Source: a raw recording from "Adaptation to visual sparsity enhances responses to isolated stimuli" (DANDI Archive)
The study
The authors use two-photon imaging of genetically targeted optic-lobe neurons in living, head-fixed Drosophila to ask how the ON (brightening) and OFF (darkening) motion pathways adapt to stimulus sparsity, that is, whether contrast changes are rare and isolated or dense.

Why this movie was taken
It is one of many recordings across cell types and flies, not chosen for what it shows. Mi1 neurons (ON-pathway medulla cells) express GCaMP6f (brighter = more calcium; genotype +;UASGC6f;R19F01) in a female 2-7 days old. Top: fluorescence. Bottom: difference from each pixel's median over the clip (grey none, white brighter, black dimmer). One plane; first minute (0-59.69 s) of an 8 min recording; 4 raw frames averaged per frame, about 0.31 s each at the stated 13 frames/s (the file also carries a conflicting rate of 3). Stimulus identity and times are not recorded; scale unknown; orientation may be rotated or mirrored. Background was subtracted and the image smoothed; bleaching was not corrected. Large alignment jumps were undone in 42 raw frames; remaining whole-image jumps, paired black-white edges (possible tissue motion), faint stripes (stray stimulus light) and speckle are not neural activity.

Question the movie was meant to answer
Does calcium in Mi1 neurons change during visual stimulation, and if so when, where and in which direction?

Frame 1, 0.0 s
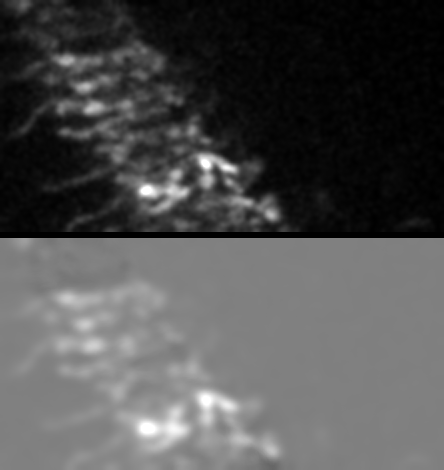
Mi1 neurons are columnar cells of the medulla, roughly one per column and so per point in visual space. From other work, photoreceptors drive the lamina neuron L1, whose glutamate inhibits Mi1. Brightening hyperpolarizes L1 and lifts that inhibition, so Mi1 depolarizes, calcium enters, and its cholinergic terminals excite the ON motion detector T4 in layer M10. The inhibition is not a single synapse: Mi1 loses its ON response in whole-fly GluClα mutants but not when GluClα is lost from the cell itself, and GABA acting on Rdl contributes (PMC6845231). Mi1 arborizes mainly in M1, M5 and M9/10. The experiment asks how this ON signal adapts when contrast changes are sparse or dense; GCaMP6f reports the calcium behind it.

Here the plane cuts a band of Mi1 neuropil, in which side-by-side rows of varicosities are probably neighbouring columns, joined to thin processes that are probably axon shafts or cell-body fibres. Which medulla layer is in view cannot be told without orientation or scale.

Signal already stands at about 1.5 to 2.7 times its one-minute median in most of these arbors, most strongly in a cluster of thick varicosities toward the lower end of the band; only the columns at the far upper end sit at their median. Calcium is therefore probably elevated in many columns together, perhaps by a recent brightening or the onset of scanning. Uncorrected bleaching would also make the first frame look high, so a later return to this level would favour calcium.

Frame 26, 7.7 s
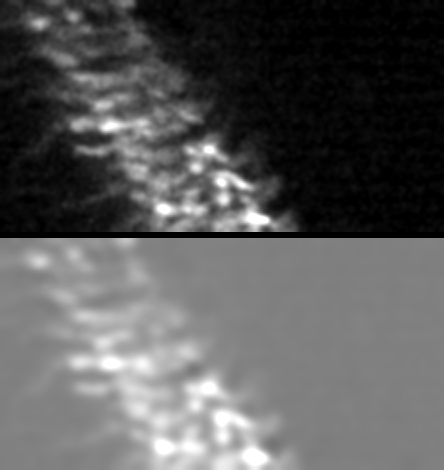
Mi1 calcium surges across the band three times, and the third surge travels from column to column. Calcium first climbs to about 2 to 3.4 times its median at 0.3 s, then drains to about half its median by 3.7 s while the varicosities stay sharp and in place. No stray stimulus light is visible yet, so this opening response may be to the scanning laser or to a display change that leaves no stripes. GCaMP6f can fall faster than this, so calcium itself probably declined over a second or more.

Stray-light stripes appear at about 4.0 s, and by 4.3 s nearly every arbor and its thin process is back near twice its median. The display coming on probably acted as a wide brightening that lifted L1's inhibition in all columns together. This response is gone by 5.2 s.

The third surge starts at the upper end, which jumps about fivefold between 7.1 and 7.4 s while the lower columns are still at half their median; these follow at 7.7 s and the thick varicosities there become brightest. Columns view neighbouring points in space, so a bright edge or bar crossing the visual field would recruit them in this order, though separate local brightenings could too. Such recoveries from low levels rule out bleaching as the main cause of the falls. The tissue sits about one arbor spacing away during this surge, but the varicosities remain recognizable.

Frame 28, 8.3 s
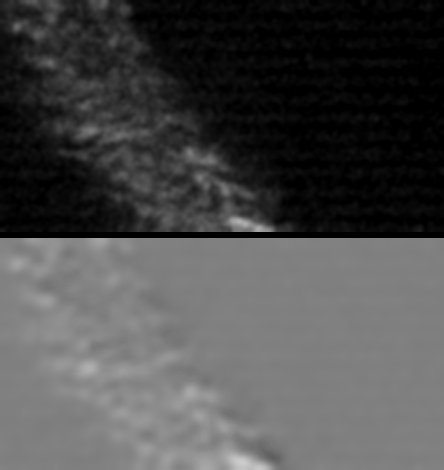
Mi1 calcium falls out of the surge within about half a second, and the upper columns lead. The upper end peaked at 7.4 s and was already dimming at 7.7 s, when the lower columns reached their maximum; by 8.0 s the same varicosities are recognizable and nearly in place but dimmer along the whole band, and the lowest group fades last. Each column therefore gives a brief response and the response is passed along the band, as expected if a bright edge or bar moved on. Rapid adaptation in each column would give the same sequence.

The fall is close to GCaMP6f's own decay, so calcium entry probably dropped faster than the signal shows. It does not return to the starting point: at 8.3 s the arbors hold about 1.1 to 1.7 times their median, against roughly half their median just before the surge. Mi1 thus keeps a higher calcium level after the transient, perhaps because the scene in front of these columns is now brighter on average. The tissue also shifted and blurred at 8.3 s, so part of the second step may be focus.

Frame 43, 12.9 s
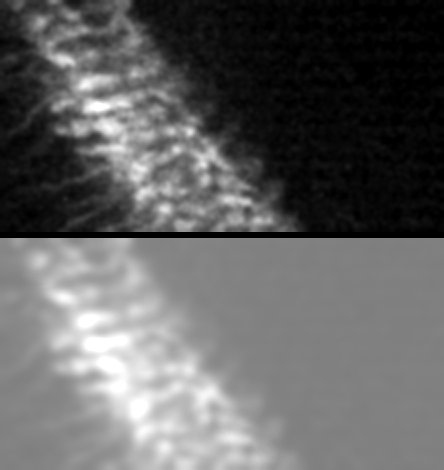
Mi1 calcium climbs slowly for four seconds, then a new surge enters from the lower end of the band. From 8.6 to 12.3 s the upper columns drift from about 1.3 to 2.2 times their median, while the lowest varicosity group is brightest at 9.2 to 9.8 s and then fades. This slow, uneven rise suits cells that each sample a small patch of a scene that is brighter on average, though small focus changes could contribute.

At 12.6 s the lower columns roughly double within one frame, to more than three times their median, while the upper end stays at about its earlier level. By 12.9 s the central and upper-middle columns reach about four times their median and the thin processes brighten with them, so calcium probably rises along whole neurites. The 12.9 s view is blurred and differently aligned, but the 12.6 s view matches the frames before it, so the lower end's lead is real.

Recruitment from the lower end upward is the reverse of the surge at 7.4 to 7.7 s. A bright edge or bar moving back across the same columns, about 5 s after its first pass, would explain both, with L1's inhibition lifted column by column. Two passes do not yet prove it.

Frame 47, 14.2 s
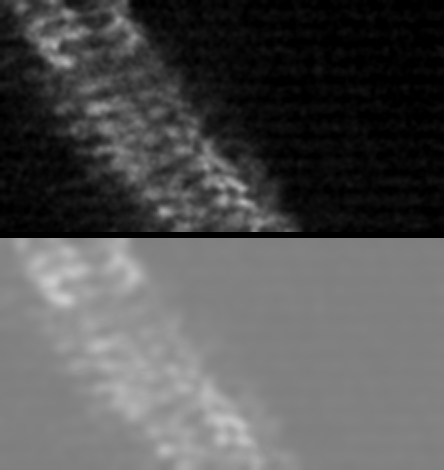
Mi1 calcium completes its sweep at the upper end and then subsides slowly across the band. The upper-end arbors peak only at 13.2 s, at nearly four times their median, by which time the lower columns that led have already lost about a third of their signal. Lower, central and upper columns thus peak in turn within about 0.6 s, which favours a bright edge or bar crossing the columns over one flash seen by all of them.

The tissue switches between two slightly different planes or alignments here, so like views must be compared: 12.9, 13.5 and 14.2 s show a steady loss across the central columns, and the sharper 13.2 and 13.8 s views also dim. This supports a real calcium fall as the brightening passes or the cells adapt.

The fall stops early. At 14.2 s every part of the band is still about 1.7 to 2.3 times its median, and the thin processes, though weak, mark the same cells. Some ON drive probably persists, lifting the level on which the brief surges ride, and slow calcium clearance may add to it.

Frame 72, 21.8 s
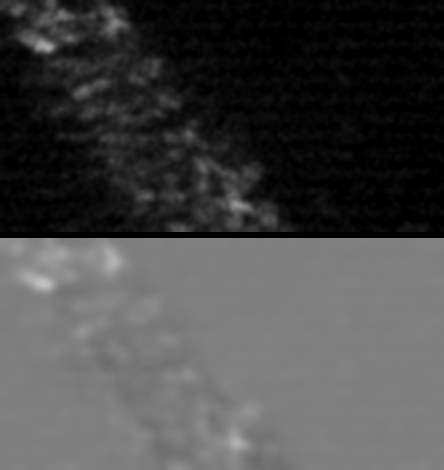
Mi1 calcium stays raised for about five seconds, is swept by another surge from the upper end downward, and then drops to low levels. From 14.5 to 19.4 s most arbors hold about 1.5 to 3 times their median. Matching views at 16.6 and 19.4 s show central and lower varicosities dimming gradually, consistent with slow adaptation or weakening ON drive, while the upper end holds better.

The surge then starts at the upper end at 19.7 s, reaches the central columns at 20.0 s, where signal nearly doubles, and the lowest ones at 20.3 s. The views are closely aligned and sharp, so calcium really enters in that order. It repeats the direction of the 7.4 to 7.7 s surge, about 12 s later, and opposes the one at 12.6 to 13.2 s. A bright edge or bar moving back and forth over these columns would lift L1's inhibition in just such alternating sequences.

Between 20.3 and 21.2 s calcium then falls two- to threefold in aligned views, central arbors ending slightly below their median and the thin processes fading. This removes the sustained rise as well as the surge, so the background ON drive has probably gone too, perhaps through darkening that restores L1's inhibition. The upper end keeps a modest excess.

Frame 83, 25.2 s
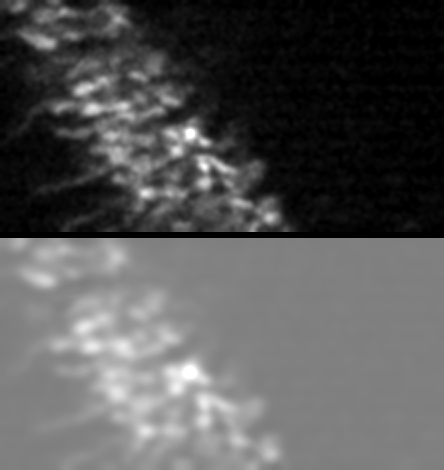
Mi1 calcium recovers modestly, subsides, then begins a new surge at the lower end. Around 22.8 s the upper-end columns rise to about twice their median and most others to about 1.1 to 1.6 times, suggesting weak or local ON input, although tissue shifts at 22.5 and 23.1 s make the exact size uncertain. By 24.6 s most of this has faded.

At 24.9 s the lowest columns double in one frame while central and upper ones have hardly changed. By 25.2 s central and lower-middle arbors stand near three times their median with their thin processes, and the upper end has only started to rise. The same varicosities stay in place and comparably sharp, so calcium really enters, probably as brightening lifts L1's inhibition.

The upper end's small gain so far therefore fits a late place in the sequence and needs no ceiling or adaptation. The order matches the surge of 12.6 to 13.2 s about 12 s earlier and reverses the one at 19.7 to 20.3 s. Surges in opposite directions now alternate, at gaps of roughly 5 and 7 s, as an edge or bar travelling to and fro would produce.

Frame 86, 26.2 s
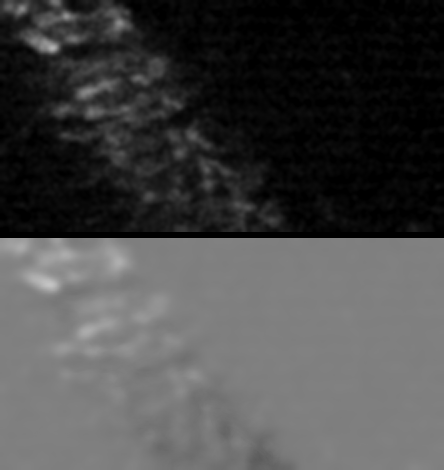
Mi1 calcium finishes crossing the band: the upper end reaches its peak while the columns that led are already emptying. At 25.5 s the upper-end arbors climb to three times their median, a further gain of about half, as the lower-end arbors lose about 40% of their signal. Central columns drop steeply by 25.8 s, and the upper end loses nearly half its peak by 26.2 s. The varicosities stay sharp with only a small shift, so focus loss is an unlikely cause.

Because neighbouring columns view neighbouring points in space, rise and fall in the same order fit a bright bar, or a brief response to a bright edge, passing over the receptive fields one after another. Each column's L1 would release Mi1 from inhibition and then restore it. Brief local brightenings at different times could imitate this, but would have to follow the column order.

The lower end finishes at about half its median. That is the level it held before the 7.7 s surge, so it is probably a return to low baseline; suppression below rest need not be invoked, because the median includes the long raised period from about 8 to 20 s.

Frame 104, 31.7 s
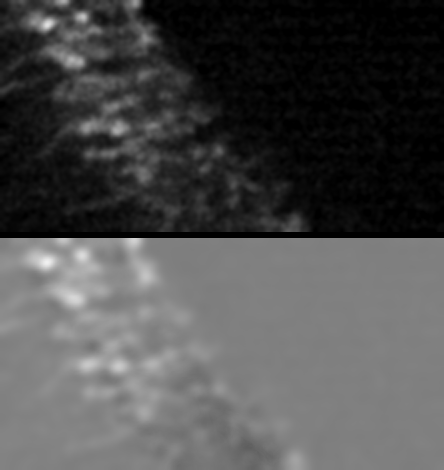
Mi1 calcium rises weakly in different columns at different times, then a strong surge begins at the upper end. After the upper-end arbors dim by 27.1 s, a small lower group brightens by 28.0 s, followed by the lower-middle cluster at 28.9 s, together with a thin process leading to it, probably from the same cell. Central varicosities peak at about 1.6 to 1.9 times their median near 29.5 to 30.5 s, as the upper-middle arbors dim, and one lower-end varicosity flares at 30.8 s and fades by 31.4 s.

These small, staggered changes suit columns receiving local or low-contrast brightening, each gating Mi1 through its own L1 input. The early spread up the band could reflect a weak moving feature, but the late lower-end flare breaks that order.

By 31.4 s almost every column is at or below its median. Then, at 31.7 s, the upper-end arbors jump about threefold in one frame and the upper-middle ones rise with them, while the lower columns are still low. The tissue shifts in this frame, but a shift would not raise one end alone. This is probably the leading part of another wave of ON input, entering from the same end as at 7.4 and 19.7 s.

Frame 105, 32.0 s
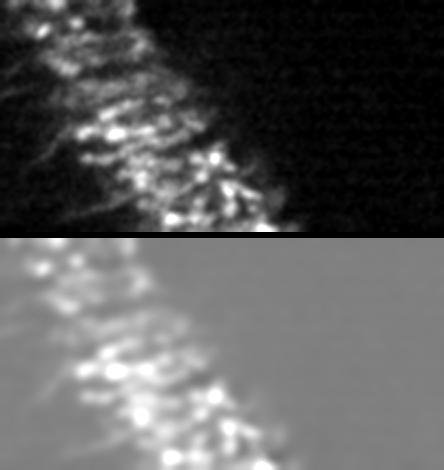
Mi1 calcium spreads from the upper columns to the rest of the band, so within 0.6 s the whole band is active. Lower arbors that sat below their median at 31.7 s now stand three to four times higher than it, the central ones more than three times, and the thin processes reaching them brighten too. Calcium entry therefore probably rises along whole neurites as brightening lifts L1's inhibition from each column in turn. The alignment is nearly unchanged from 31.7 s, so refocusing is an unlikely cause, though small varicosities may gain from slight sharpening.

The upper-end arbors add only a little in this frame because they had already made most of their rise one frame earlier. Their gain over the whole event, from about 0.7 to 2.7 times their median, is comparable to that in other surges, so no ceiling or missing drive is needed to explain it.

This is the third surge to run from the upper end downward, after those at about 7.6 and 20.0 s, and the spacing is close to 12 s each time. Surges in the opposite direction fall between them. The pattern looks like a regular stimulus cycle, most simply an edge or bar sweeping back and forth over the retinotopic columns.

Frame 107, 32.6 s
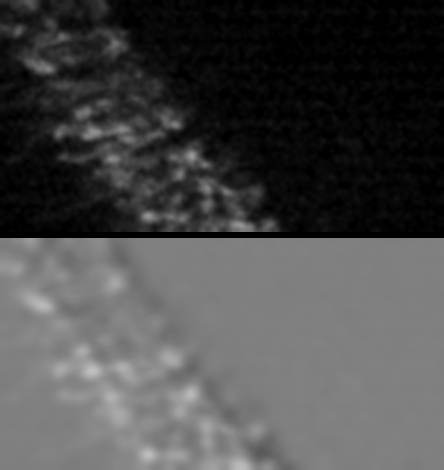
Mi1 calcium falls out of the surge within about 0.6 s, again led by the columns that rose first. By 32.3 s the upper-end arbors have lost roughly 40% of their signal and the lower ones only about 20 to 25%; by 32.6 s the whole band is down to about 1.1 to 1.4 times its median and the thin processes nearly vanish. The fall is about as fast as GCaMP6f itself can report, so calcium entry probably stopped quickly in each column, either because the brightening moved on and L1's inhibition returned or because the response to it adapted.

The early lead of the upper end favours a passing edge or bar over one widespread darkening, which should silence all columns together. The lead is about one frame, however, so this event alone cannot decide it.

Blur at 32.3 s exaggerates the first step, but by 32.6 s the same varicosities are sharp again, though displaced, and still far dimmer, so calcium has probably fallen. The dark margin beside them reflects displacement, not inhibition.

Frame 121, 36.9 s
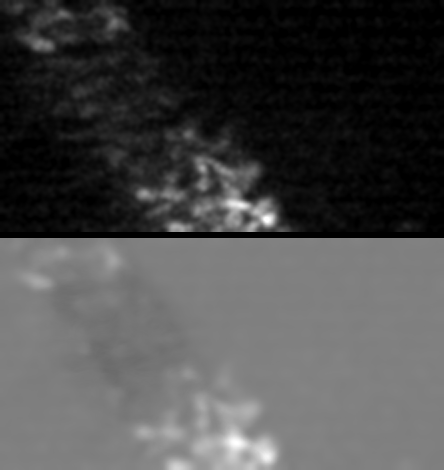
Mi1 calcium surges in one block of lower columns while the middle of the band stays silent, the clearest spatial split so far. First, residual calcium drains from most arbors, reaching or dipping below their median by 34.2 s. A lower-end varicosity group flares then and is gone by 34.8 s, and one lower-middle group stays bright through 35.4 to 36.3 s, suggesting brief local drive.

Between 36.6 and 36.9 s the lowest arbors rise almost fourfold and the next ones double; the upper-end arbors have gained modestly since 36.3 s, and the central and upper-middle ones remain below their median. The 34.2 s view is closely aligned with this one, yet its lower arbors are mostly dim, so motion cannot explain the surge. Probably brightening has lifted L1's inhibition in the lower columns only, while the columns between have not received it.

The lower end also led the surges at 12.6 and 24.9 s, so its turn comes about every 12 s. The abrupt border may therefore be the front of another wave moving up the band. It favours patterned or moving input over a whole-field flash, and it does not need lateral inhibition.

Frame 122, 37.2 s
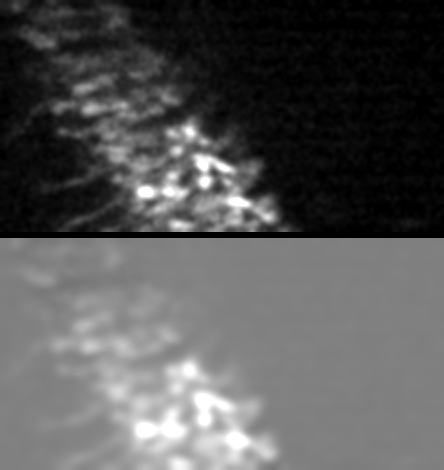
Mi1 calcium spreads from the lower block into the columns that were silent at 36.9 s, so most of the band is now active. Within one 0.3 s frame, central and upper-middle arbors go from below to above their median and lower-middle varicosities brighten severalfold. Thin processes reappear beside them, so calcium probably rises along whole neurites. The varicosities barely move, making real calcium entry likely, though slight sharpening may add to the gain.

Meanwhile the lowest-end varicosity that led the surge is already dimming and the upper-end arbors have not joined, so this is not one uniform flash. The border at 36.9 s was the moving front of recruitment. An edge or bar travelling across the visual field would lift L1's inhibition column by column in this way, and the order is the same as at 12.6 to 13.2 s and 24.9 to 25.5 s. Separate local brightenings would have to repeat the same sequence three times, about 12 s apart, which is less likely but not excluded.

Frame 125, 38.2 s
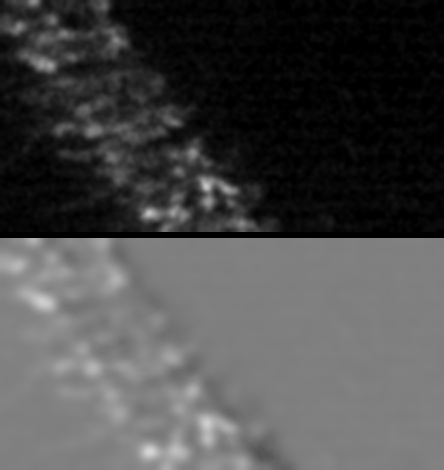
Mi1 calcium drains out of the lower columns while the upper-end columns light up, so activity shifts along the band rather than ending everywhere at once. Between 37.2 and 37.5 s the lower varicosities lose most of their signal and their thin processes nearly vanish, while the upper-end arbors brighten severalfold. Blur at 37.5 and 37.8 s exaggerates the lower loss. By 38.2 s, though, the same varicosities are sharp again, displaced but still far dimmer, so the calcium fall is probably real and calcium entry was cut quickly, perhaps by a local darkening that restored L1's inhibition.

The upper-end arbors have faded from their peak but remain brighter than at 37.2 s. Some others there simply moved into view, and the dark margin reflects displacement, not inhibition.

Peaks in the lower, then central, then upper-end columns within about 0.6 s support a bright region sweeping the visual field. However, the upper end's earlier modest rise at 36.9 s means separate local brightenings remain possible.

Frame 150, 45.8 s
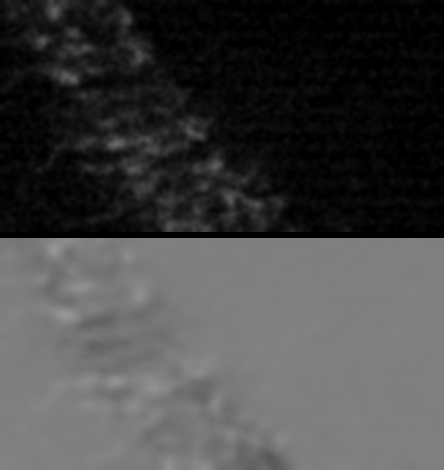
Mi1 calcium drains over several seconds, rises locally in the lower columns, then surges from the upper end downward and returns to or below its median. From 38.2 to 40.6 s the upper-end and central arbors fade steadily, slowly enough to suggest adaptation or weakening ON drive. The lowest-end varicosity stands out at 39.7 to 41.2 s, at more than twice its brightness in the equally aligned view at 36.6 s, so its column probably receives local drive. At 42.5 to 42.8 s the lower columns rise to about twice their median while the upper ones stay low, though the tissue is moving.

The surge is seen in well-aligned views. The upper end rises from 43.7 s and peaks at 44.3 s, the central arbors at 44.3 to 44.6 s with their thin processes, and the lower ones at 44.6 s, when the upper end is already falling. By 44.9 s the upper columns are below their median while the lower ones are still nearly twice theirs. This repeats the order of the surges near 7.6, 20.0 and 32.0 s, again about 12 s after the last, as an edge or bar on a regular path would produce by lifting L1's inhibition in turn.

The peaks, about twice the median, are smaller than in earlier surges, which may reflect adaptation or a lower starting level. By 45.8 s calcium is low in nearly all columns.

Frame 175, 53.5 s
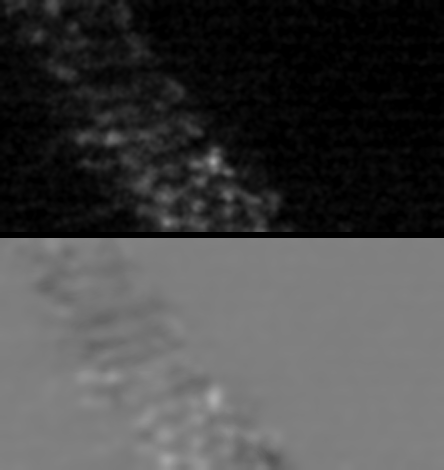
Mi1 calcium sinks to a low level, surges from the lower end upward and collapses again, before the lower columns partly recover. By 47.1 to 48.3 s nearly the whole band is at about 0.4 to 0.7 times its median, close to its level before the 7.7 s surge, so these cells have probably returned to a low baseline with L1's inhibition strong. The lowest-end varicosity stays bright, several times its level in equally aligned quiet views, suggesting a local ON drive there.

By 49.5 s the lower and lower-middle columns have reached nearly twice their median while the upper end is still below its own; at 49.8 s the central arbors peak with their thin processes and the upper end reaches about 1.7 times its median, in a closely aligned view. At 50.2 s the upper columns remain high as the lower ones fade, though the tissue has shifted. This is the fourth surge in that direction, about 12 s after the one near 37.3 s, and fits a returning edge or bar that lifts L1's inhibition column by column. The upper end joins as strongly as its neighbours once its turn comes.

By 51.1 s the surge is gone. Blur exaggerates that drop, but arbors remain low in the clearer 52.3 s view, and the lowest-end varicosity has dimmed too, so ON drive was probably withdrawn widely.

At 53.5 s lower arbors exceed their level in the similarly displaced 45.8 s view, while upper-end ones are dimmer. This opposite change suggests local brightening, not refocusing alone.

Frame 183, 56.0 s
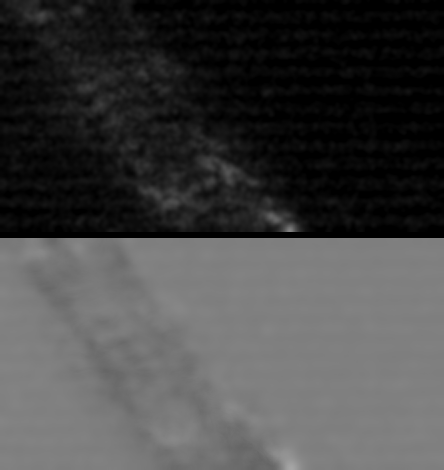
Mi1 calcium spreads into the central columns, drains from most of the band, then rises briefly in one small group. Between 53.5 and 54.5 s, while the lower arbors stay raised, central varicosities brighten in a closely aligned view, suggesting local ON drive has reached their columns. The gain is small, to about 1.1 to 1.3 times the median, well short of the band-wide surges. Blur at 54.8 s exaggerates the loss that follows, but arbors remain dim and mostly below their median in the sharper 55.1 s view, so calcium entry was probably cut, perhaps as darkening restored L1's inhibition.

At 55.4 s varicosities at both margins of the lower-middle band brighten together, while their neighbours stay quiet, and a thin process is visible with them by 55.7 s as they begin to dim. This fits one or a few Mi1 cells activated along their neurites by a small bright spot. They have largely faded by 56.0 s, though blur contributes. The lowest-end varicosity is bright at 55.1 s, partly because movement brought it into view.

Stray-light stripes are present throughout and do not follow these rises and falls, so they show that the display is on but not what it is doing.

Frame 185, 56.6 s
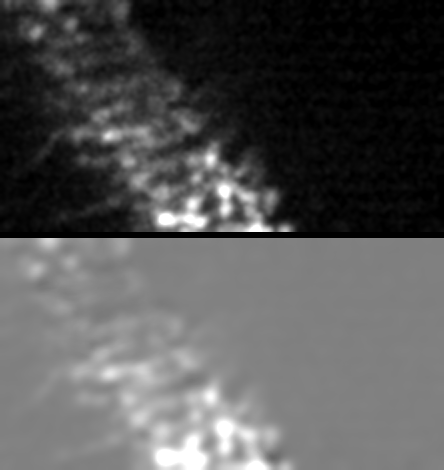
Mi1 calcium surges again from a low state, and its peak moves from the upper and central columns to the lower ones within about 0.3 s. At 56.3 s nearly the whole band except the lowest columns rises. Upper-end arbors and central varicosities beside the thin processes are strongest, and those processes reappear. Blur at 56.0 s exaggerates this first step.

By 56.6 s lower varicosities already recognizable at 56.3 s brighten severalfold, to at least three to four times their median, while upper-end ones dim and one central row stays bright. The tissue shifts slightly, so a tilted focus change may contribute, but the large lower gain probably reflects real calcium entry as L1's inhibition lifts there. The upper columns have probably lost their ON drive or begun adapting.

This order is opposite to the lower-to-upper surges near 37.3 and 49.8 s and the same as those near 7.6, 20.0, 32.0 and 44.5 s, which recur every 12 s or so. Two frames alone could not establish motion, but the repeated alternation makes an edge or bar moving back and forth over the columns the most likely cause. The upper end starts far below its median and gains strongly, as do columns elsewhere.

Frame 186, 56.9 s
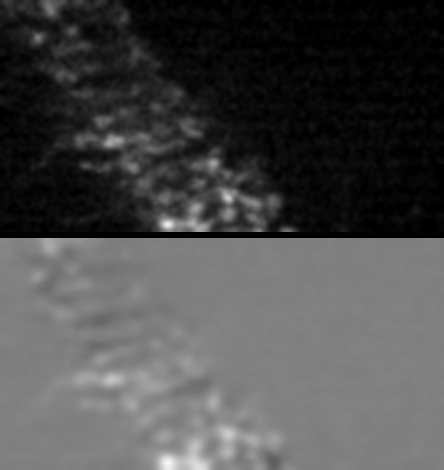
Mi1 calcium falls out of the surge across the whole band, so the lower columns' peak lasted only about one 0.3 s frame. Lower varicosities lose roughly half their signal or more (the brightest were saturated in the display at 56.6 s). They shift slightly but look at least as sharp, so focus loss is an unlikely cause. A drop this quick is close to GCaMP6f's own decay, which suggests that calcium entry largely stopped, probably because the brightening moved on and L1's inhibition returned, although rapid adaptation after a brief brightening could contribute.

The loss follows the order of the rise. Upper-end and upper-middle arbors, already fading at 56.6 s, end near or below their median, and the thin processes nearly vanish. One central row dims less, and the lower groups, which peaked last, remain well above the rest, so those columns may keep some ON drive or simply have more calcium left to clear. The thin dark lines beside the arbors mostly reflect displacement, so they do not show suppression.

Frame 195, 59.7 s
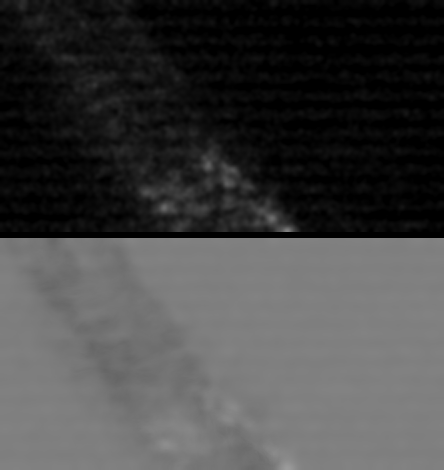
Mi1 calcium finishes draining from the surge, leaving most columns quiet while a few lower ones show weak local activity. By 57.2 s the same varicosities, almost unmoved, dim along the whole band, so calcium is really falling. Blur exaggerates the next step, but from 58.5 s the upper and central arbors are sharper and at about 0.4 to 0.6 times their median, probably because L1's inhibition is strong again. Bleaching is not needed to explain this low state: the upper and central columns were just as low between 5.5 and 7 s, before the surge at 7.7 s.

Between 58.5 and 58.8 s, in aligned views, lower arbors brighten modestly while upper ones stay low and the lowest-end varicosity fades, suggesting local ON drive in those lower columns. They remain brighter, relative to their median, than the rest of the band at 59.7 s, although the tissue has shifted.

The lowest-end varicosity is hidden when the tissue is displaced, which makes some of its appearances abrupt. In aligned views, however, its signal ranges from about 0.3 to 2.8 times its own median over the minute, and it is often high when the band is quiet, so its column is probably driven locally and is not just bright at rest.

